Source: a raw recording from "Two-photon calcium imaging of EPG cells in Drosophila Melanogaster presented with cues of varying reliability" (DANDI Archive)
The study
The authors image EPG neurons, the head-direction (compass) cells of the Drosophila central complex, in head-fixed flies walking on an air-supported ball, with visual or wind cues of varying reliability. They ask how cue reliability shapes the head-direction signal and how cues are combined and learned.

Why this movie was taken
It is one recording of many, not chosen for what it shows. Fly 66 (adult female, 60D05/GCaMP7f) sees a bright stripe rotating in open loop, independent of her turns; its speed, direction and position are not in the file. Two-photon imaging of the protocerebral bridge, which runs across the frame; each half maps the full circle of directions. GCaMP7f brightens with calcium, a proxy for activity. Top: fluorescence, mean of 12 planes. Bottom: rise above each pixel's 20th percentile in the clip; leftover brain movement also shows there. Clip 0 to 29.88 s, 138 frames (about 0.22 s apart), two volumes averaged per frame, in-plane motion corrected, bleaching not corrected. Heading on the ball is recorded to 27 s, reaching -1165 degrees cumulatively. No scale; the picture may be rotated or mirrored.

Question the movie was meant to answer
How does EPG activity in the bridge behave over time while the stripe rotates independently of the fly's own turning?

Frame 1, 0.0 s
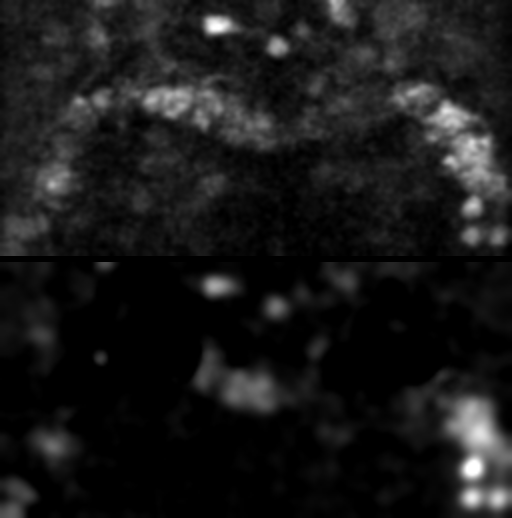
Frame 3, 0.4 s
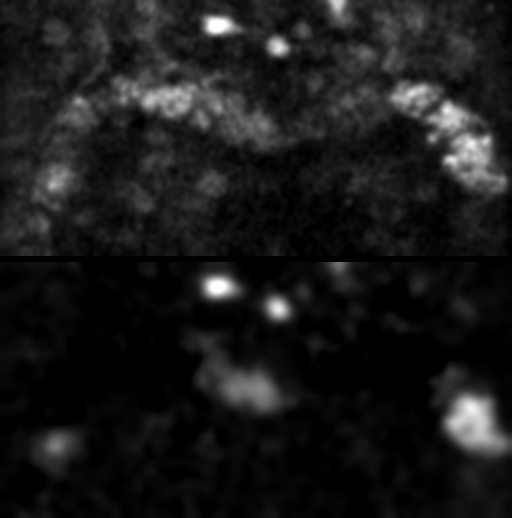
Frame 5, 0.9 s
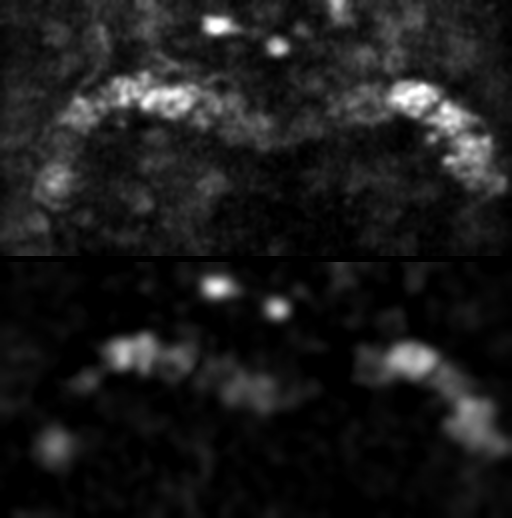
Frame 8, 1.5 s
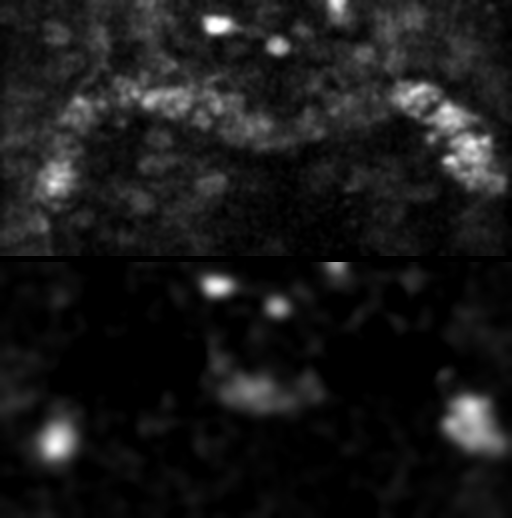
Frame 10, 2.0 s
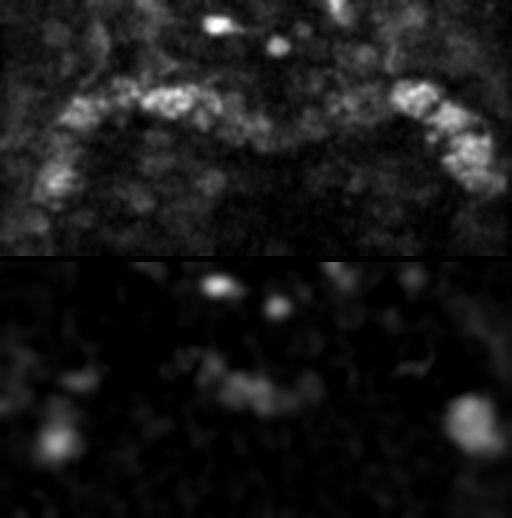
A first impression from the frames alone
One clock of about 1.9 s seems to run through the whole clip, including the stretches described as brief excursion, parked bump and diffuse dip. Seen: main mid-arm pulses in the kymograph are centred near 0.9, 3.2, 4.9, 6.7, 8.7, 10.5, 12.5, 14.4, 16.5, 18.2, 20.0, 22.2, 24.1, 26.0 and 27.7 s (read by eye). That is 14 intervals in about 26.8 s, mean about 1.9 s, each roughly 1.7 to 2.3 s. The notes gave this period only to the laps and later swings. Here the 0.7 to 1.1 s excursion is one beat, and the 4.1 s dip divides the 'parked' period into two more. Inference: a single periodic drive, most simply a stripe turning near 190 degrees per second, may act from the start. The bump answers it with partial excursions, dips, laps or swings at different times. If so, apparent parking would be failed following rather than absence of drive. Caveat: brief extra flickers near 11.5, 15.4, 20.8 and 28.9 s were left out, and that choice favours regularity.

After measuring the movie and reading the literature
Fly compass keeps a 1.94-second beat throughout
In one half-minute recording, a fly's compass cells kept one beat of about 1.94 seconds in all 15 cycles, including the first four, when their activity only rocked and did not go round; the beat matches a bright bar circling the fly at one of the study's speeds, though the bar's own record was not available.

Two tests are missing: the stripe trace is not in the file, and no second movie at this speed was available. What follows is one recording of one fly.

The compass neurons show one rhythm through the clip. Unclipped fluorescence along the bridge has a dominant line at 1.94 s. All 15 cycles lie within 51 degrees of the phase set by the rest of the clip, and the four before 8 s lie within 42 degrees of a pattern learned only after 8 s. Both arms agree when treated separately, and no window from three other movies scored as high.

The first reader's basis needs tempering. Their 15 pulses were a selection; with every flicker kept, peak times are not regular. Before 8 s a slow component is larger than the clock. Between 2.4 and 8.1 s, power is not above noise and the phase-shuffled amplitude test fails; the per-cycle phase score passes (p = 0.011-0.039). Early locking is therefore well supported for 0-8 s and moderately for the parked stretch.

The stripe is the best explanation, but by inference. The study used 60, 90 and 180 degrees per second among other speeds, and four of five open-loop movies run 2-3% above one of these; the fifth fits less well. The closed-loop movie has no such line. The same fly beats at 3.9 s elsewhere, so it is not an intrinsic period. Turning by the fly cannot be excluded, because heading is sampled once a second.

Could the processing have made it? Averaging two volumes gives frames 0.22 s apart, ample for a 1.94 s period. The mean of 12 planes hides depth, and the 20th-percentile display was avoided by using the top panel. Frame mean, a bright blob and residual shift carry some of the rhythm, so slight movement is not ruled out, but antiphase lobes along the bridge argue against light or rigid shift as the source. Dropping the first 0.6 s changes nothing.

The bump's response changes. Four of four early cycles rock with little net travel; of 11 later ones, five are laps or near-laps and six are swings. Fly 66 in its slower trial also locks (7 of 7 cycles within 61 degrees) with little net travel. Parking here looks like failed following under continuing drive. The mechanism is untested, including a kick from the missing arena panel.

The source paper ran this speed test and points to Extended Data Fig. 7, which I could not see. Bumps that slide or jump to moving bars are known (PMC5306390). What may be new is stripe-period rocking before laps; aligning all 180 and 200 degree trials to the stripe record would settle it.

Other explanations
1. Chance grouping: very unlikely for the clip (power p 0.0005 in each later segment); for 2.4-8.1 s about 0.15-0.2, as amplitude tests fail and per-cycle tests pass.
2. Rhythmic turning by the fly (0.04): heading and bump 1 s steps correlate -0.24 and heading velocity peaks at 0.227 Hz, but 1 Hz sampling cannot resolve 0.515 Hz. The fly turned 1165 deg, opposite in sign to the 4.4 turns of net bump travel, so a self-motion share of net travel is not excluded.
3. Light leak or movement (0.02): background R2 at 0.515 Hz 0.017 and 0.048; but whole-frame mean 0.22, residual shift 0.20 (SD 0.1 px) and a bright blob 0.12 do carry it. Similar shift locking occurs in other movies at their own frequency. The antiphase lobes along the bridge are not what uniform light or a rigid shift would give. Axial motion was not measured.
4. Intrinsic oscillator (0.01): period changes in the same fly.
5. Once-per-turn kick at a non-uniform part of the arena; a panel was missing in the top row. Still stripe-driven; not separable here (about 0.15 as a contributor).

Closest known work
Nearest: PMC12321575 (opened by keyword passages): same data, same test of cue speed. Left as possibly new: within one trial, stripe-period locking while the bump only rocks, before laps begin.
PMC5306390 (opened by passages): model summarising Seelig and Jayaraman; the bump slides or jumps to a moving bar. Same visual drive; no fast-stripe locking without laps in the passages read.
PMC12724720 (opened by passages): EPG plasticity; only a closed-loop stripe found.
PMC11065082, PMC11365315 (not opened, abstract snippets): attractor models of cue and self-motion conflict.

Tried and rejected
Regular spacing of all detected peaks: failed. Power and phase-shuffled amplitude in 2.4-8.1 s: not significant. Exact nominal speeds: R2 0.174 at 180, 0.321 at 185, 0.009 at 200, 0.005 at 150 deg/s. Bump-angle phase locking before 8 s is weak (PLV 0.17 and 0.31 for the two directions); the locking is seen in the glomerular pattern, not as a rotating angle. Standing rather than travelling early response: suggested by pooled fits, not significant per cycle (p = 0.13). rec_15982045 scores high at 0.5155 Hz (Re 0.69), as the second harmonic of its own line, so it was left out of the empirical null. Heading as driver: no support at 1 s resolution.

